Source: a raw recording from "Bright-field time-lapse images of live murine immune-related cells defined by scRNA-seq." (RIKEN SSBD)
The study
The depositors filmed single live mouse cells, then isolated each with an automated cell picker and assigned its type by single-cell RNA sequencing. One set covers three cell lines (T cell, leukemia, hematopoietic progenitor), the other primary blood mononuclear cells (CD4+ T, CD8+ T and B cells).

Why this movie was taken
It is one of many recordings that pair a cell's label-free appearance with its sequenced type. This cell was assigned to the leukemia line; the lines were apparently imaged as a mixture (inferred from the file name). Greyscale bright field, 20x objective, one focal plane; brightness is optical contrast and depends on focus, not a reporter. 30 frames, 1 min apart, 0 to 29 min. The field is a 32 x 32 µm crop, enlarged 4x from 100 x 100 px (0.08 µm per pixel as shown), so fine detail is limited. The crop appears re-centred on the cell in each frame, so travel cannot be read and other objects may shift. Any other cell in view is of unknown type. No treatment, stimulus or control is recorded; medium, temperature and substrate are unknown.

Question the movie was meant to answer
None is stated for this movie; what do the cell's outline, size and internal texture look like, and do they change over 29 min?

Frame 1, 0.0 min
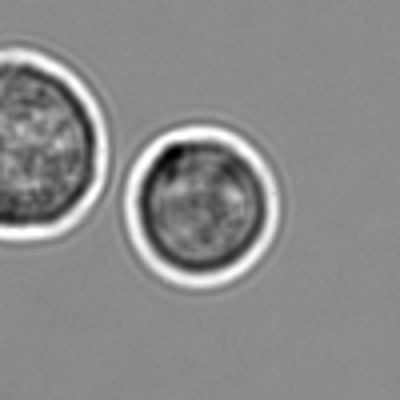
The leukemia cell is resting as a nearly round, suspended cell, its spherical form set by cortical tension: an actomyosin layer under the plasma membrane pulls evenly against the pressure of the cytoplasm. It measures roughly 10 µm across inside its bright refractive edge, and no protrusion, bleb or cleavage furrow breaks the outline, so it shows neither a crawling shape nor division. The smooth, sharp boundary fits an intact membrane, though one frame cannot prove viability.

In blood-lineage cells of this kind, a large nucleus usually fills most of the volume, leaving a thin shell of cytoplasm with mitochondria, vesicles and lipid droplets. Here the mottled, rounded interior is probably mostly nucleus, but no nuclear envelope can be traced. A compact dark patch lies against the cortex on the side toward the neighbour, with brighter patches just inside; these could be clustered organelles, a cytoplasmic pocket beside an off-centre nucleus, or a local membrane fold, since contrast depends on focus.

The neighbour, of unknown type, is larger (about 13 µm) and more coarsely granular, and a narrow gap separates the two cells. With no stimulus recorded, the movie tests how stable this cell's shape, size and internal organisation are over half an hour.

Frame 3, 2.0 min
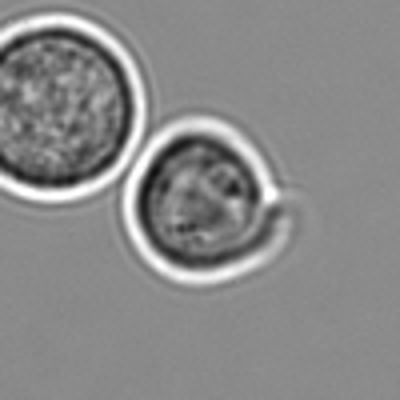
The leukemia cell is not passively resting, as I first described it. Between 1 and 2 min it breaks its round symmetry and pushes out a smooth protrusion, about 2 µm deep, on the side away from the neighbour. A pale arc separates this crescent from the granular interior, so the front is probably organelle-poor cytoplasm. That fits a bleb: cortical contraction raises pressure, and cytoplasm flows out where the cortex is weak or has detached from the membrane. An actin-driven lamellipod seen edge-on, or partly out of focus, could look similar. The arc may be old cortex or the nuclear edge.

The dark patch seems to shift from the cortex near the neighbour, inward at 1 min, then to near the base of the protrusion. If it is one structure, the contents are rotating or streaming, or the whole cell is rolling.

The neighbour turned angular at 1 min and rounded up by 2 min, so its cortex is active too. The neighbour also does most of the moving: measured against the faint fixed texture of the background, it shifts roughly 2–4 µm per minute, while the leukemia cell shifts less than 1 µm. The cells' edges now nearly touch, but no adhesion is shown.

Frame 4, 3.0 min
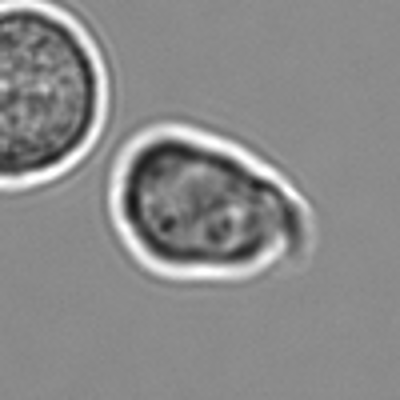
The leukemia cell has turned its local protrusion into whole-cell polarity. It stretches from a near-round body into a pear about 15 µm long and 9 µm wide, with the broad end toward the neighbour and the narrow end away from it. Granular contents now reach the base of the protrusion, so the cytoplasm is flowing or being squeezed forward, probably by contraction of the rear and flanks, which flatten or dip slightly inward. A thin, low-contrast cap still leads, which probably means little cytoplasm and few organelles there.

A protrusion that persists while the body follows is less like a brief, isolated bleb and more like an amoeboid leading edge, driven by actin assembly, a stable bleb or both. The dark internal structures have changed position again, fitting internal rearrangement or rolling.

The gap to the neighbour widens to roughly 2 µm with no visible tether, arguing against firm adhesion. Against the fixed background texture, the narrow end advances about 4 µm and the broad end about 2 µm, while the neighbour shifts about 1 µm the other way. The leukemia cell may therefore be crawling away, although passive drift could account for part of so small a step.

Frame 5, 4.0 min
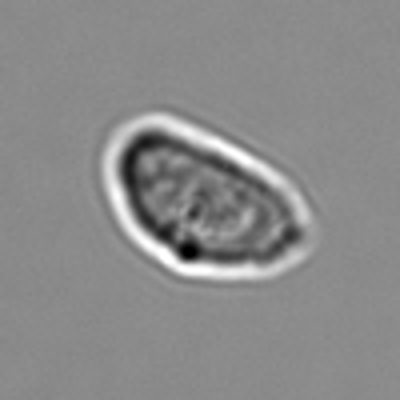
The leukemia cell keeps its long axis and consolidates its polarity instead of rounding up again. Granular contents and a dark cortical rim now extend almost to the narrow end, and the thin leading cap has shrunk to a faint margin. Against the fixed background texture both ends advance about 2 µm, so the body has probably flowed into the protrusion while cortex reassembled beneath its membrane; simple retraction of the cap does not fit. The far flank is now straighter, consistent with continued cortical tension.

A very dark spot about 1–1.5 µm wide now sits against the opposite flank, where the outline bends slightly. It may be the granule seen inside at 3 min, carried about 3 µm outward by streaming or rolling, or a different vesicle, lipid droplet or membrane fold coming into focus.

The neighbour has left the view without a visible tether. The leukemia cell shifts only about 2 µm, so the neighbour must have moved at least about 7 µm itself, by active crawling or passive drift. The separation is therefore mostly the neighbour's doing.

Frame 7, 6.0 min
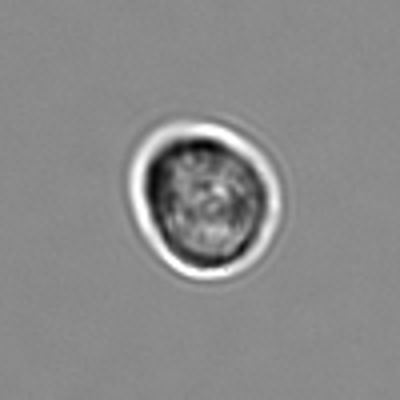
The leukemia cell gives up its polarity and rounds up again, so the consolidation I described at 4 min was short-lived. Most of the shortening comes in the first minute, as the roughly 16 µm body shrinks to about 12 µm and then to a slightly angular 10–11 µm. Cortical actomyosin has probably pulled the narrow front back into the body once protrusive activity or weak grip faded. The smaller outline needs no loss of volume, because an elongated body becoming a sphere covers less area. An elongated cell tipping upright could look similar.

At 5 min an oblique dark band with bright patches beside it crosses the interior near the retracting end, next to a smoother rounded region. This may be the edge of the nucleus or a fold of surplus membrane and cortex formed as the cell shortened. By 6 min the band and the earlier dark spot are gone and the interior is evenly mottled, so the contents have been rearranged, the cell has rolled, or they have left focus.

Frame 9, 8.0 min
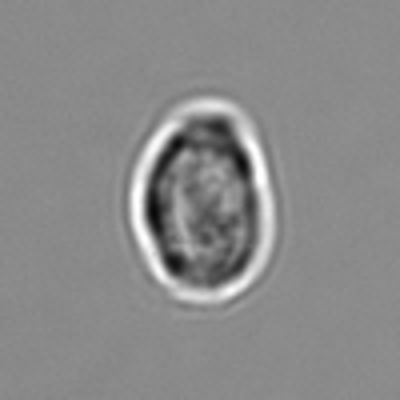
The leukemia cell breaks symmetry again, so the rounding at 6 min was a pause between bouts of shape change. At 7 min it extends a thin, ragged projection about 2 µm from one end, where the dark cortical rim is interrupted. This irregular edge suits an actin-rich ruffle or small lamellipod better than the smooth bleb I favoured at 2 min, though a trailing membrane tail or a bit of attached material could look similar.

By 8 min the projection is gone and the cell has stretched to about 14 by 9 µm. Against the fixed background texture, the formerly ragged end has advanced 2–3 µm and the opposite end has followed by 1–2 µm, so the body has probably flowed into the projection. The opposite end now narrows into a blunt cap, with a dark band across its base; because this end moved inward, a contracting rear fits better than a new bleb. The ragged end therefore probably leads, although one small step could be drift.

A dark patch stays on the flank near the former projection, possibly an organelle cluster or cortical fold.

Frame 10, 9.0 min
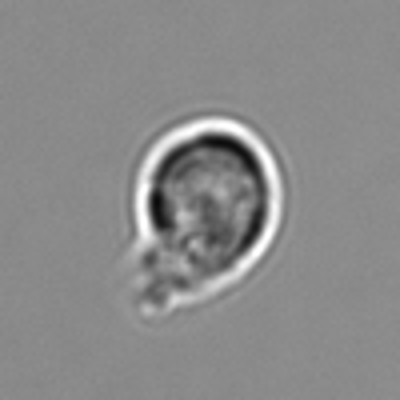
The leukemia cell rounds out the blunt cap I described at 8 min and draws its body back from the opposite end, leaving a larger, ragged projection beside the dark flank patch. The body shortens to a smooth dome about 9–10 µm wide. The projection extends about 4 µm beyond it and lacks the thick refractive rim, so it is probably thin or spread flat. Against the fixed background texture the body shifts about 2 µm away from the projection, while the tip stays within about 1 µm of where that end lay at 8 min.

Granular contents run from the body into the projection, which makes a simple bleb unlikely. The 7 min projection arose near this end, so a persistent polarity cue may mark it, though rolling makes that uncertain. A thin, actin-rich front that spreads while contraction of the dome pulls the body back fits well. A trailing uropod is possible, but in other recordings of this line the ragged, thin-rimmed end leads and the uropod is a smooth, thick-rimmed knob.

The dark patch persists on the flank just above the projection's base, as organelles or folded cortex. The sharp rim around the dome argues against general lysis.

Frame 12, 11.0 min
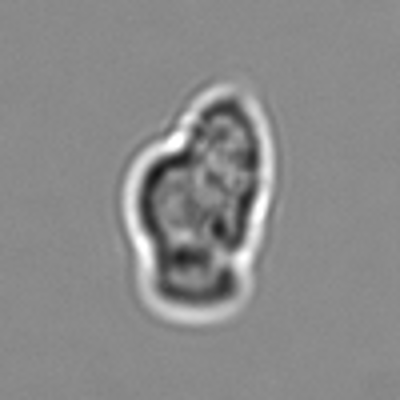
The leukemia cell has gone from one ragged projection to a many-lobed, strongly polarised shape, probably as regional contraction squeezes cytoplasm into several weaker areas. By 10 min the ragged projection has become a smoother, rimmed end of a roughly 17 µm oval. By 11 min that end is a broad, rounded cap about 4 µm deep beyond a shallow waist, while the opposite end tapers and one flank bulges above a sharp notch.

Against the fixed background texture, the whole cell shifts about 9 µm toward the capped end in the last minute. Its direction matches the axis of the former projection, so the cap is probably the front and the tapered, granular end the rear, which weakens the trailing-uropod reading I kept at 9 min. Crawling at this speed is plausible for a leukocyte, but drift in the medium or a shift of the stage could add to it.

The waist and notch probably mark contractile cortex or membrane folds. The unequal lobes and lack of preceding mitotic rounding make cytokinesis unlikely.

The dark flank patch beside the projection is compact at 10 min. By 11 min a dark spot and band lie inside near the cap, perhaps the same material displaced.

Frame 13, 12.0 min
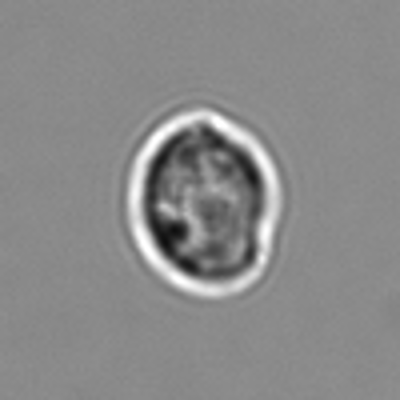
The leukemia cell collapses its lobes back into one compact body, its second large rounding after that at 5–6 min. Within a minute it shortens from about 17 to 12–13 µm inside the refractive edge while staying about 9 µm wide. The cap, side bulge and tapered end merge into a nearly smooth oval. Against the fixed background texture the cell shifts another 6 µm in the same direction, the tapered end by about 8 µm and the capped end by about 4 µm. The shortening therefore comes from the rear closing on the front, probably as cortical contraction retracts it, although drift of the whole cell may contribute.

A shallow dent on one flank, with a small bulge beyond it, may be what remains of the waist, either cortex still contracting locally or a membrane fold. The merging of the lobes strengthens the case against cytokinesis.

A dark spot about 1.5–2 µm wide now lies against the opposite flank beside a bright streak. It may be the former spot or band carried outward, or another organelle or fold entering focus. The continuous rim gives no sign of rupture.

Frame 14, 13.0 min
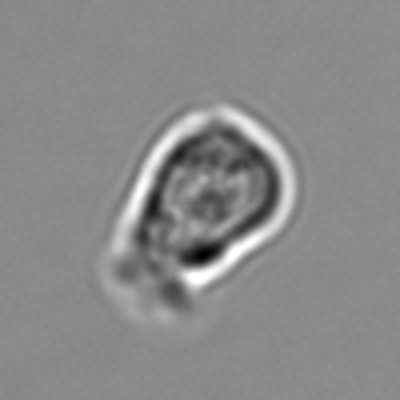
The leukemia cell breaks symmetry again within a minute of rounding up, and returns to nearly its 9 min form: a smooth dome with a ragged projection. The projection reaches about 4 µm beyond the dome and is about 7 µm wide. It lacks the thick refractive rim, so it is probably thin and spread, or lying outside the focal plane. Against the fixed background texture its tip advances about 4 µm while the far side of the dome stays nearly in place, so this is an outward protrusion and not a tail left by a retreating body. With its uneven edge and scattered dark granules, it suits an actin-rich ruffling front better than a simple bleb. In migrating T cells such a lamellipod marks the front and the uropod the rear (PMC2808253), so an organelle-bearing uropod is now less likely.

A large dark patch again lies on the flank beside the projection's base, next to a slight inward bend. It may be clustered organelles or cortex folded by contraction at the neck, and the repeated pairing strengthens the idea of a polarity axis that survives rounding.

The dome contains a rounded region about 6–7 µm across with a pale margin and darker centre. It is probably the nucleus, left behind as cytoplasm enters the projection.

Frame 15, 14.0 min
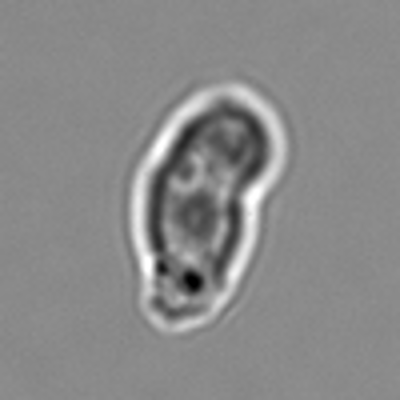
The leukemia cell elongates along its existing axis into a two-lobed body about 18 µm long and only about 8 µm wide, probably because flank contraction squeezes cytoplasm lengthwise. The smooth dome has become a rounded lobe, set off by a sharp notch on one flank and a weaker bend opposite. This may be a contractile band that cytoplasm pushes through, as in other amoeboid leukocytes, or a one-sided membrane fold.

The former ragged projection is now a narrower, rimmed end holding dark granules. Against the fixed background texture it advances another 1.5–2 µm while the rounded lobe stays in place, so it is still protruding and has probably filled with cytoplasm. In other recordings of this line, crawling cells carry a smooth, thick-rimmed knob behind such a constriction as their uropod. The rounded lobe here may be the equivalent rear, although the granules at the opposite end are unusual for a front.

The broad flank patch gives way to a compact 1.5 µm spot inside the projection's base, with a smaller one nearby. If it is the same material, clustered organelles fit better than a cortical fold. The putative nucleus is no longer traceable as one rounded region; it may be squeezed or out of focus.

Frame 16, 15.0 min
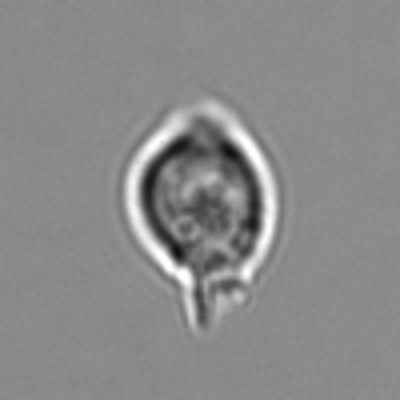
The leukemia cell rounds its body up and leaves the former projection as a thin remnant, probably because cortical contraction pulls cytoplasm back faster than the thin margin can follow. The two lobes and flank notch merge into a lemon-shaped body about 9–10 µm wide inside the refractive edge. From its narrowed end extend a straight strand about 4 µm long and 1–2 µm wide and a shorter, ragged stub.

Against the fixed background texture the whole cell shifts about 10 µm away from this end within the minute, and the strand's tip moves with it. A strand firmly held to the substrate would have stayed behind or stretched, so an anchored retraction fibre is unlikely. A collapsing ruffle or lamellipod folded edge-on fits best, as seen at the ragged front in other recordings of this line; a loose uropod remnant remains possible. Because the cell moves this far while losing its front, it may have let go and been carried by the medium, or the stage may have shifted.

At the opposite end, the dark rim is interrupted beneath a small low-contrast cone, possibly a new front or bleb. The compact dark spot is gone, so its material was drawn inward, dispersed or left focus. A ringed body about 2 µm across, perhaps a vacuole, now lies nearer the strand; a similar one lay beside the cortex at 14 min.

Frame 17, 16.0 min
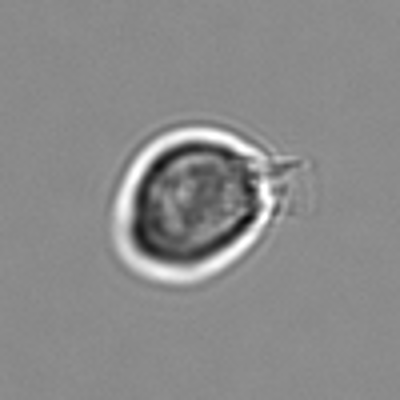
The leukemia cell continues rounding up, drawing in its pointed end and reducing the ragged end to a frayed tuft. The cone and rim gap opposite have given way to a smooth, continuous edge, so I now doubt that the cone was a new front; a brief bleb or a membrane peak left by retraction fits better. Cortical tension has probably become more even, leaving a slightly angular body about 10–11 µm long inside the refractive edge.

Fine strands about 2–3 µm long splay from one pole, within a very thin, fan-like sheet. Spikes set in a thin fan are best read as actin-rich microspikes in a small ruffling lamellipod, and other recordings of this line show nearly the same fan at the end opposite the uropod; retraction fibres are less likely. A dark band lies against the cortex at their base, perhaps crowded organelles or folded membrane.

The axis of this pole has swung by roughly 90°, and against the fixed background texture the cell shifts a further 12 µm, back close to where it was at 10 min and earlier. Turning and moving this far without an elongated, crawling shape suggests a loosely attached cell rolling or being carried, although a stage shift could also explain the displacement. The tuft may be the same pole turned or a new front. The ringed body is no longer distinct.

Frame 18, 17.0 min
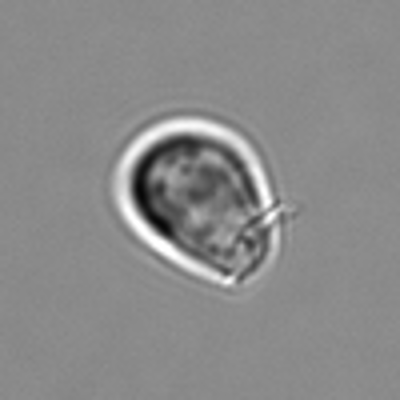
The leukemia cell stops rounding and opens a new lobe at or beside the tufted pole, probably because cortical contraction of the smooth dome and protrusion at the tuft together drive cytoplasm there. Within a minute it becomes a teardrop about 13 µm long and 9 µm wide. The narrower end is a cap roughly 3–4 µm deep with a thin, weakly refractive edge, and small dark granules lie in it and along its base. Against the fixed background texture this end advances 2–3 µm while the dome stays nearly in place, so it protrudes outward.

The frayed tuft has mostly gone, leaving a single strand about 4 µm long that crosses the edge at the cap's base and ends 1–2 µm outside. It is probably a ruffle seen edge-on, swept back over the cell; ridges like this cross the outline at the ragged front in other recordings of this line. A membrane crease between dome and lobe, or an overlapping fibre, could look similar. The thin sheet at 16 min may have filled with cytoplasm, which favours a protrusive front over a uropod remnant, but a bleb growing beside it also fits. The rim breaks at the cap's pointed corner, probably a thin or folded margin.

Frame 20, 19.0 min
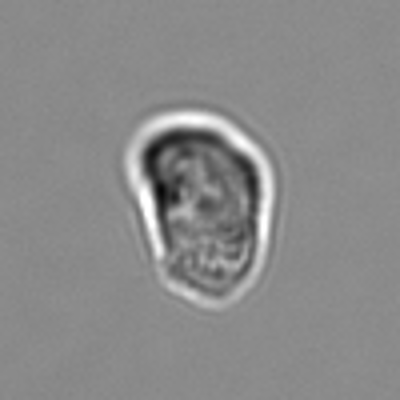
The leukemia cell draws its pointed lobe in, then lengthens again with that end apparently filled by granular cytoplasm, probably as contraction of the smooth body drives its contents into a persistently weaker pole. At 18 min the teardrop becomes a blunt oval about 12–13 by 9 µm, and the strand disappears, so it was a short-lived ruffle or fold and not a lasting tether. The rim is still patchy at that pole, with dark clumps inside and along the adjoining flank.

By 19 min the cell is about 14 µm long, and its narrower end holds fine, densely packed texture. This may be organelles crowded out of the broader end, where the nucleus probably lies, or ruffled membrane seen face-on. Filling weakens the case for a fresh, organelle-poor bleb, but not for an older bleb or a former lamellipod into which the body has flowed. A dark flank patch remains beside a slight inward bend, possibly contracting or folded cortex. The polar axis has turned again by roughly 60°, by pivoting, rolling or relocating the lobe.

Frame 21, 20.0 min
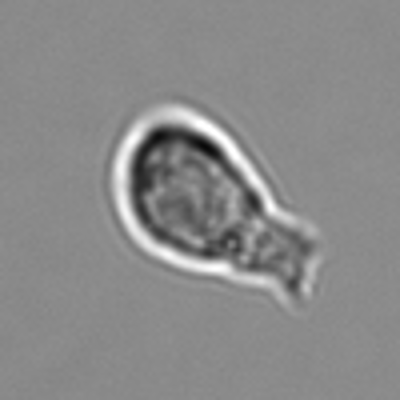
The leukemia cell pushes its broad, granule-filled end out into a narrow neck with a flared tip, probably by protruding at the tip while contraction around the flanks squeezes cytoplasm past the bulky dome. In one minute it lengthens from about 14 to 18 µm. Against the fixed background texture the tip advances about 4 µm and the far side of the dome hardly moves, so the end extends outward and is not a tail stretched by a retreating body. The dome stays about 9 µm wide, while the projection is only about 5 µm across. The dome's large, mottled oval is probably the nucleus, held back at the neck while smaller organelles pass.

The tip ends in two pointed corners with a concave, weakly refractive edge between them. A ruffling front with two actin-rich corners fits this best; membrane under tension between two adhesion points could have the same outline. The granules running into it argue against a fresh bleb.

A ringed body about 2 µm across, perhaps a vacuole, sits at the neck, resembling the one at 14–15 min, so it may have been out of focus since. The projection again forms at the granular pole, supporting a lasting polarity axis.

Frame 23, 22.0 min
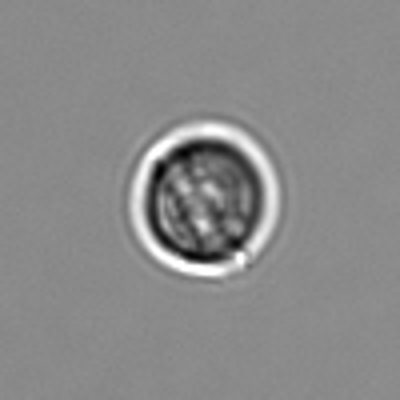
The leukemia cell abandons its stretched form and contracts into its roundest shape since the start, probably because cortical tension evens out as the projection loses its hold or stops protruding. In the first minute, the narrow neck and two-pointed tip merge into a broad, angular body about 14 µm long. Dark granules crowd near one corner, beside a smooth, paler lobe about 4 µm wide, which is probably a bleb raised by contraction. By 22 min the lobe has been absorbed, leaving a sphere about 9–10 µm across inside the refractive edge.

The tip withdraws about 8 µm toward the dome without a visible strand, and the cell ends within a few micrometres of where it was before protruding, so any attachment at the tip was too weak or short-lived to pull the body forward. A bright nodule about 1 µm wide interrupts the rim, with a dark patch just inside; it may be gathered membrane left by the collapsed front, and may mark the old granular pole if the cell has not rolled. Earlier roundings reversed within minutes, so this is probably another pause; the otherwise continuous rim shows no rupture.

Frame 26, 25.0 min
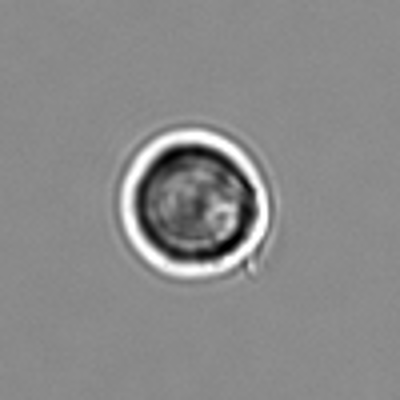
The leukemia cell breaks its rounded pause, as expected, but only briefly: one small bout of polarity is withdrawn within a minute. At 23 min it becomes a blunt oval about 12 by 9 µm, with a broad, granular lobe beside the former nodule and only a thin refractive rim there. Contraction of the smoother end has probably pushed organelle-rich cytoplasm into this weaker pole.

By 24 min cortical tension has apparently drawn the lobe back into a sphere about 9–10 µm across. A dark band crosses the interior to a small rim break, resembling the band at 5 min, and may be surplus membrane folded in during rounding, a ruffle collapsed over the cell, or the nuclear edge. It is gone at 25 min.

The cell is still asymmetric at 25 min: a bright cluster with a small ringed body, perhaps a vacuole, sits beside dark cortex at a slight corner, opposite a rounded, probably nuclear region. A tuft about 1 µm long protrudes nearby, probably microspikes or a small ruffle, though a membrane remnant or attached material is possible. The polarity axis may therefore outlast the shape.

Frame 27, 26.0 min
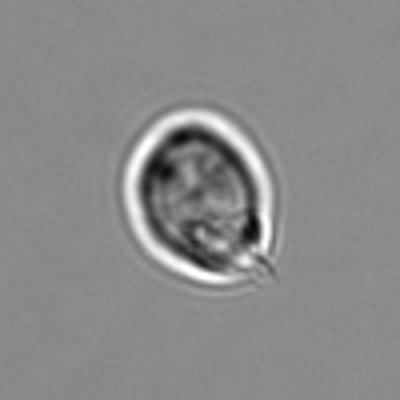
The leukemia cell repolarises at the pole marked by its small tuft, changing in one minute from a near-sphere into a teardrop about 12–13 µm long and 9 µm wide. The body tapers into the tuft, where the thick refractive rim gives way to a bright spot and fine strands reaching about 2 µm outward. This makes loosely attached material less likely. Against the fixed background texture the tufted tip advances 2–3 µm and the opposite side barely changes, so the pole extends outward; fibres pulled taut by a retreating body would not do this. Actin-rich microspikes or a small ruffle on a new front therefore fit best, with a uropod the weaker alternative.

Bright material and curved dark bands now crowd the tapered pole, with a dark patch on the flank beside it. They may be the cluster and dark cortex seen nearby at 25 min, which would support a polarity axis that survives rounding. The broad, mottled end probably holds the nucleus, with organelles displaced toward the tuft. A separate dark spot about 1 µm wide appears near the opposite cortex, so not all granules gather at this pole. The softer rim may mean the cell is flattening, although a focus shift would look similar.

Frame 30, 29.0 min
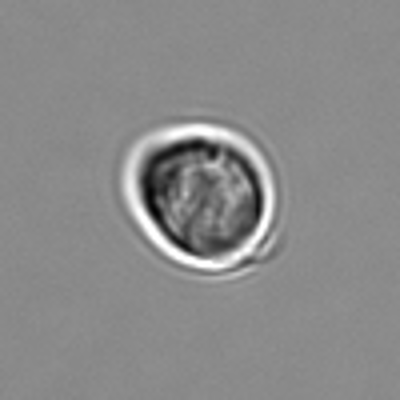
The leukemia cell withdraws its tapered pole and leaves a thin appendage on a nearly spherical body, probably because cortical tension evens out and draws cytoplasm back from the small front. By 27 min the body is about 10 µm across, with a closed rim and a forked strand extending 3–4 µm beyond it. At 28 min the strand curves and crosses a break in the rim, ending about 2 µm inside the outline, either lying over the cell or continuing as a membrane fold. A ruffle seen edge-on and swept back over the cell fits best, because similar ridges fold over the ragged front in other recordings of this line; a slack uropod remnant is possible. By 29 min the rim has closed, leaving a low flap, so the ruffle has probably been largely resorbed, though the strand may have folded or left focus.

A dark spot stays roughly opposite the strand through 28 min, supporting a lasting internal axis; a smaller spot at 29 min may be different.

Over 29 min, the cell repeatedly polarises and rounds to about 10 µm, without visible division or rupture. Against the fixed background texture it ends about 3 µm from where it started, so its repeated protrusions gain almost no ground.

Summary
The leukemia cell behaves as a contractile, amoeboid cell. Cortical actomyosin probably rounds it when tension is even, and squeezes cytoplasm toward a weaker or protrusive pole when it is not. It starts as a sphere about 10 µm across (0 min), protrudes by 2 min, stretches to roughly 16 µm by 4 min and rounds by 6 min. It lengthens again at 8 min, becomes many-lobed at 11 min and compacts at 12 min. At 14 min it is two-lobed, about 18 µm long, with a one-sided notch and dark granules near one end. A ragged remnant stays on the rounding body at 15–16 min. A granular pole fills by 19 min and pushes out into a narrow neck at 20 min, and the cell is round at 22 min. Weaker bouts follow at 23 and 26 min, ending at 29 min in a near-sphere with a small flap. No division or rupture is visible.

The faint fixed texture of the background lets travel be estimated despite re-centring. In several bouts (13, 17, 20 and 26 min) the ragged end advances 2–4 µm while the smooth end hardly moves; the fronts at 17, 20 and 26 min are then wholly or partly withdrawn. Between 10 and 14 min the cell shifts roughly 17 µm, first toward its ragged end, and by 16 min it is back near its starting place. Crawling may explain the outward part; drift in the medium or a stage shift could explain either part. It finishes about 3 µm from where it began.

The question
Largely answered for this cell. Outline clearly changes: round at 0, 6, 22 and 29 min, oval at 8 min, two-lobed at 14 min, and tapered at 19 and 26 min. Texture also changes, from evenly mottled to sorted, with granules near one end at 14 min and fine texture packed into the narrow pole at 19 min; rolling or focus may explain part of this. Size shows no lasting trend, because the rounded cell returns to about 9–10 µm. Length grows while width shrinks slightly, which fits constant volume, but one focal plane cannot measure it. Three other recordings of this line share a ragged, thin-edged front, usually with a smooth uropod-like knob opposite. One progenitor and one T-cell-line recording lack such a front. So few cells cannot show whether this feature identifies the line.

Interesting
1. The cell alternates between polarising and rounding, usually within one to four minutes, yet ends almost where it began. This could reflect an unstable cortex in which RhoA–myosin contraction competes with protrusion, or a front that grips the substrate too weakly to pull the body along. The alternation is certain; its mechanism is a guess. Faster imaging of myosin and F-actin reporters, with Rho-kinase or Arp2/3 inhibitors and substrates of different adhesiveness, would test it.

2. A ragged, often granular pole seems to survive rounding (13–14, 15–20 and 23–29 min), and from 16 min it stays within one sector of the cell's surroundings. It is probably a ruffling front: it extends outward, and its fans and edge-on strands match those at the ragged front in other cells of this line, one of which leaves fibres behind its smooth end. Its granules are harder to explain, because migrating T cells carry their microtubule-organising centre behind the nucleus, in the uropod (PMC2808253). I am fairly sure of the recurrence and moderately sure that it is a front; the cell may also roll. Tracking F-actin, centrosome, ezrin and nucleus in three dimensions would test it.

3. A one-sided notch at 14 min and a neck at 20 min suggest that the nucleus stays behind while granules pass. This could be contractile squeezing or a membrane fold. My confidence is low without a nuclear label; DNA, membrane and myosin markers would separate these.

